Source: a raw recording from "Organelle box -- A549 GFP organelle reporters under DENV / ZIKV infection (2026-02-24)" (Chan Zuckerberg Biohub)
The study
Live A549 human lung adenocarcinoma cells, each well carrying one GFP-tagged organelle marker, were imaged in 3D on a spinning-disk confocal in uninfected, Dengue-infected and Zika-infected wells. The collection lets organelles be compared across these conditions over time.

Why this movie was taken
It is one of 17 uninfected control fields for the PEX3 marker (wells A6 and B6); this one is from well A6. No virus was added here. Two grey panels show one field: left, GFP-PEX3, marking peroxisomes; right, label-free phase, one plane, reconstructed from brightfield. Four frames, at 0, 6, 12 and 18 h after the first frame; filming began a few hours after virus was added to the infected wells. 0.352 µm per pixel. GFP is a maximum projection that may not span the whole cell depth, shown with gamma 0.7 and fixed contrast; the brightest parts can saturate. Bleaching, drift and focus are uncorrected. Cells can move, divide or detach unseen between frames. Machine-predicted nucleus and membrane channels are not shown. The field was not chosen for what it shows and may be uneventful.

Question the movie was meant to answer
In uninfected cells, what do the number, brightness and arrangement of PEX3-labelled peroxisomes, and the cells themselves, look like over 18 h, and does anything change?

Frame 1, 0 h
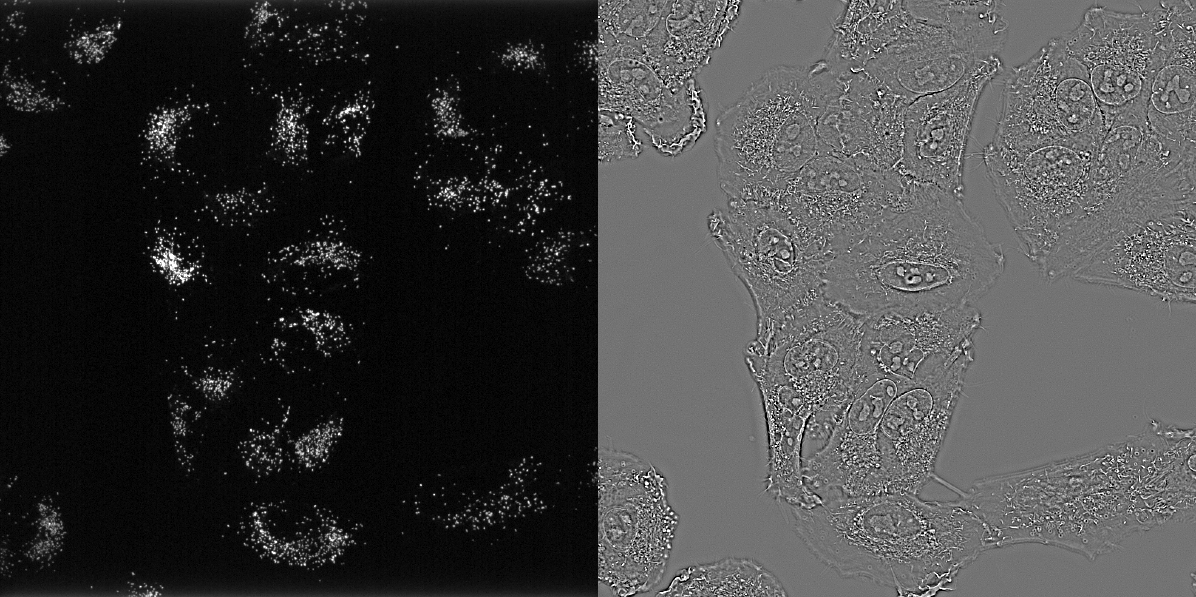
These A549 lung epithelial cells keep a dispersed population of peroxisomes, small single-membrane organelles that oxidise very-long-chain fatty acids, start ether-lipid synthesis and break down hydrogen peroxide. PEX3 sits in their membrane and docks PEX19, the chaperone that delivers new membrane proteins, so GFP-PEX3 marks the organelle itself. Peroxisome number reflects growth and division balanced against pexophagy, and microtubule motors help set position. In other work, peroxisomal MAVS supports antiviral signalling, and dengue, West Nile and Zika capsid proteins lower peroxisome abundance. Seizure of PEX19 was the first explanation, but a Zika capsid mutated in its PEX19-binding motif still lowers abundance in A549 cells [PMC8874546]. This uninfected field supplies the baseline for such effects.

The cells now look healthy and interphase: they are spread in adherent islands with open substrate between them, their nuclei hold distinct nucleoli, and none is clearly rounded for division. Their peroxisomes are mostly separate puncta with little diffuse or reticular signal, as expected if PEX3 is well targeted. Many cells gather them beside the nucleus, probably near the microtubule-organising centre; one low in the central island wraps them in a crescent around its nucleus, while the elongated cell beside it spreads them along its length. Brightness and crowding already differ between neighbours, probably through unequal tag expression, peroxisome number or cell thickness, so later changes must be judged against this spread.

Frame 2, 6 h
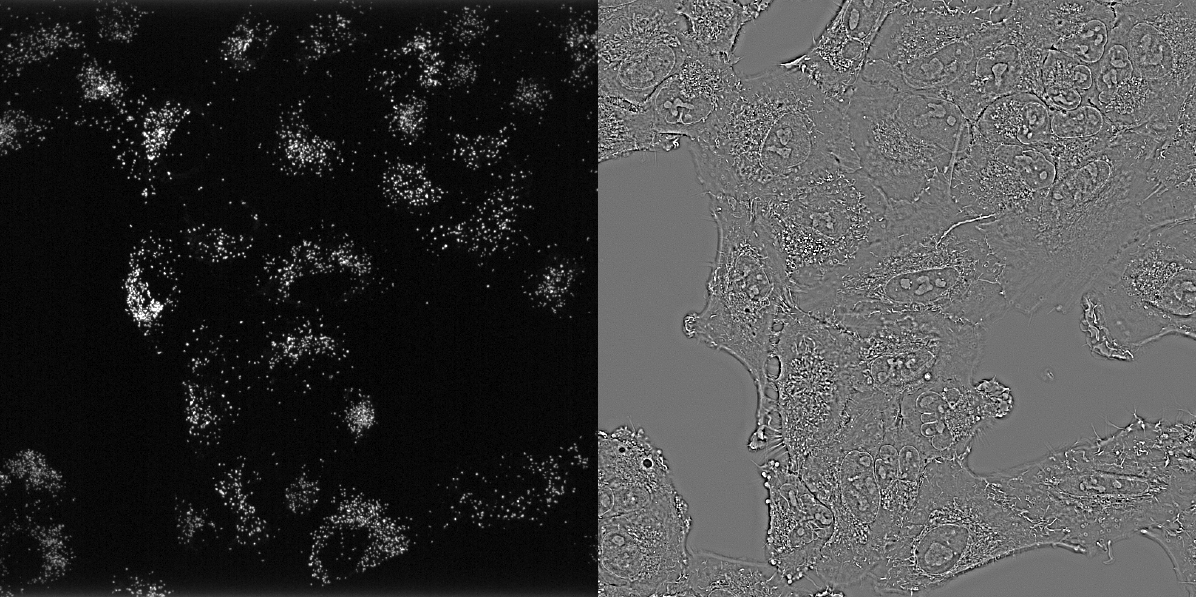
The cells have migrated and spread enough to close the gap between the central and right-hand islands at the top, making a continuous sheet, while open substrate remains lower down. More nuclei now crowd the upper right, some small and closely paired; division and inward migration could both contribute, but neither was caught.

Peroxisomes stay discrete and abundant through this remodelling, so the extra PEX3 patches mainly reflect more cells in view rather than clear proliferation per cell. Their positions do change: the bright cell on the island's left edge has opened its dense cluster into a partial ring around the nucleus. In what is probably the same lower crescent cell, displaced sideways, the crescent now lies on the opposite side of the nucleus. Such shifts could follow reorientation of the nucleus and microtubule array during migration. By contrast, two less mobile cells mid-island keep their peroxisomes arched over the same nuclear side, suggesting that placement can persist for hours.

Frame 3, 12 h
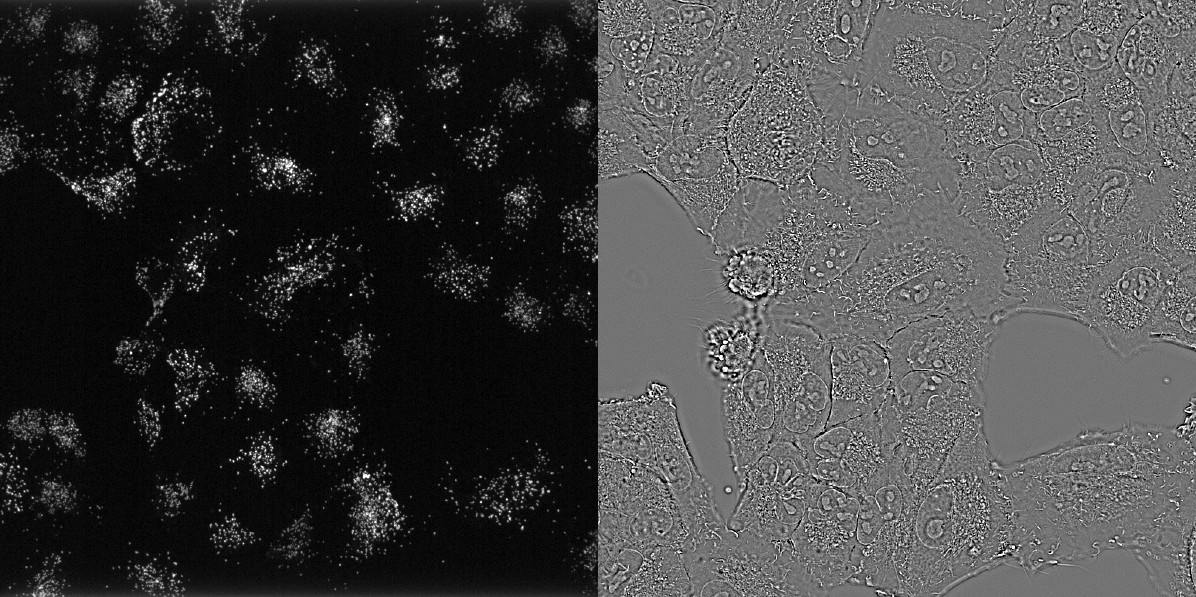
Cells are dividing here. A large cell in the upper left of the sheet is probably in metaphase: it has drawn in its margins, no nuclear envelope or nucleoli are visible, and a dense striated bar about 8 by 18 µm, likely the chromosome plate, lies across its middle. A cell with an intact nucleus and peroxisomes to one side stood here at 6 h and is probably the same one. Peroxisomes remain discrete puncta but largely leave the plate region clear, and about three quarters of the cell's PEX3 signal lies on one side of it. In HEK293 and HeLa cells, peroxisomes instead gather at both spindle poles [PMC2633614], so this cell might share its peroxisomes unequally, unless the projection misses some.

At the central island's left edge, two rounded, blebbing cells joined by a narrow bridge are probably finishing cytokinesis; fine retraction fibres mark where they were more spread. PEX3 puncta occupy both and line the bridge, so each apparently inherits existing peroxisomes. Two dying cells could also bleb, but the bridge favours division. The bright partial-ring cell from 6 h is no longer recognisable and could be the parent, yet the pair together show only about a third of its PEX3 signal. Sharing alone cannot explain that; either rounding lifted peroxisomes out of the projected depth or the parent was another cell.

Elsewhere the sheet grows denser: the right-hand cell has joined it and the lower-left gap has narrowed to a wedge. Placement persists only partly: the upper arched cell keeps its peroxisomes on the same nuclear side, its neighbour's arch is gone, and the lower crescent has condensed beside its nucleus.

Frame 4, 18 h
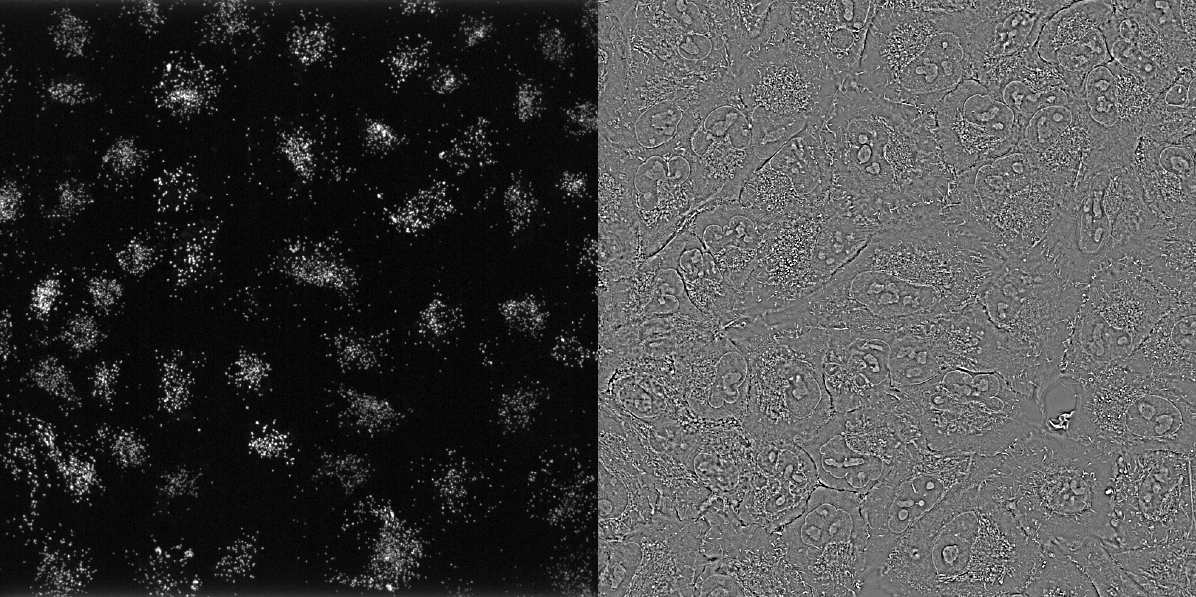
The cells have closed the sheet: the left wedge and almost all of the right-hand bay are now covered, leaving one small pore beside refractile debris. Cells probably crawled in from the free edges, with division adding bodies. The rounded pair is gone, and flat, nucleated cells with compact peroxisome clusters occupy the area. This fits daughters respreading after cytokinesis and weakens the death alternative, though the daughters cannot be matched individually.

The probable metaphase cell has also gone. Two flat cells now meet along a straight border near its place, each with an interphase nucleus and its own peroxisome cluster, and are plausible daughters. Their combined PEX3 signal is about 90% of the mitotic cell's, but one holds nearly three times as much as the other. If the pairing is right, division conserved the peroxisomes and shared them unequally, as their one-sided placement at 12 h suggested; a migrating neighbour could also explain it.

Peroxisomes remain discrete, without obvious loss, elongation or diffuse PEX3. About 52 puncta are resolved per 1000 µm² of cell-covered area, as at 6 and 12 h and slightly above the 47 at 0 h, so crowding brings no clear sign of altered biogenesis or pexophagy. The lower former-crescent cell keeps its mass on the same side of its nucleus.

The uninfected baseline is therefore stable punctate peroxisomes in a strongly remodelling sheet. Abundance should be compared per cell or per cell area, since total puncta also track cell number.

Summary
Peroxisomes bud from existing membranes, divide, and are removed by pexophagy. Motors on the cytoskeleton help position them, and cell division shares them out. PEX3, the membrane docking site for PEX19, marks the organelles themselves. At 0 h these uninfected A549 cells formed separate islands with discrete peroxisomes, often gathered to one side of the nucleus. By 6 h the upper islands had joined through spreading and migration, and several cells had rearranged their peroxisomes around the nucleus. At 12 h one large cell was probably in metaphase, its peroxisomes kept off the chromosome plate and mostly on one side, while two rounded cells at the free edge, linked by a narrow bridge carrying PEX3 puncta, were probably completing cytokinesis. By 18 h flat cells occupied both regions and the sheet was almost closed. Cell cover rose from about 61% to nearly all of the field and resolved PEX3 puncta from about 1,270 to 2,280, through division, inward movement or both. The cells thus remodelled extensively while their peroxisomes stayed punctate and kept pace with cell area, suggesting that the population was maintained as cells grew crowded.

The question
Largely answered for the field as a whole. In all four frames peroxisomes are numerous separate puncta, with no obvious diffuse PEX3, elongated network or widespread loss. Total resolved puncta rise by about 80%, but per 1000 µm² of cell-covered area they go only from 47 to 52, nearly all of it by 6 h. Number per cell was not measured directly, and overlap in a projection hides some puncta. Brightness differs strongly between neighbours throughout. The contrast of a typical punctum falls by about 17% over 18 h, and by 8–17% in three other uninfected fields. This is a modest shared decline that bleaching, focus or dimmer new organelles could each explain. Arrangement changes most: crescents, arcs and rings at 0–12 h give way largely to compact clusters by 18 h, although one 12 h ring was probably a mitotic cell. The cells migrate, very probably divide, and become nearly confluent. Without infected fields, this is only a baseline.

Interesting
1. The large central cell appears to keep its peroxisomes on the upper side of its nucleus in all four frames, while other cells rearrange theirs. Stable centrosome position or organelle tethering could explain this. Confidence is moderate, since identity rests on sparse frames. Frequent imaging with centrosome and microtubule labels, then brief nocodazole, would test it.

2. Peroxisomes may be shared unequally at division. The probable metaphase cell at 12 h holds about three quarters of its PEX3 signal on one side of the plate, and two plausible daughters at 18 h split a similar total nearly three to one, whereas HEK293 and HeLa cells gather peroxisomes at both spindle poles [PMC2633614]. Incomplete depth or mistaken daughters could mimic this. The bridged pair shows the risk: it carries only about a third of its suspected parent's signal, more loss than sharing allows. Mitosis is likely; the partition is uncertain. Imaging every few minutes through full depth with a chromatin label would measure it.

3. Peroxisomes often occupy the same perinuclear regions as dense phase granules, clearly in the central cell and the lower-edge cell at 18 h. If these are lipid droplets or lamellar bodies, the organelles might exchange lipids, but shared thick cytoplasm is a simpler explanation. In yeast, high Pex3 itself clusters peroxisomes with lipid droplets [PMC12238565], so the tagged protein could contribute. Confidence in functional contact is low. Dual labelling and contact-site reporters would distinguish these.

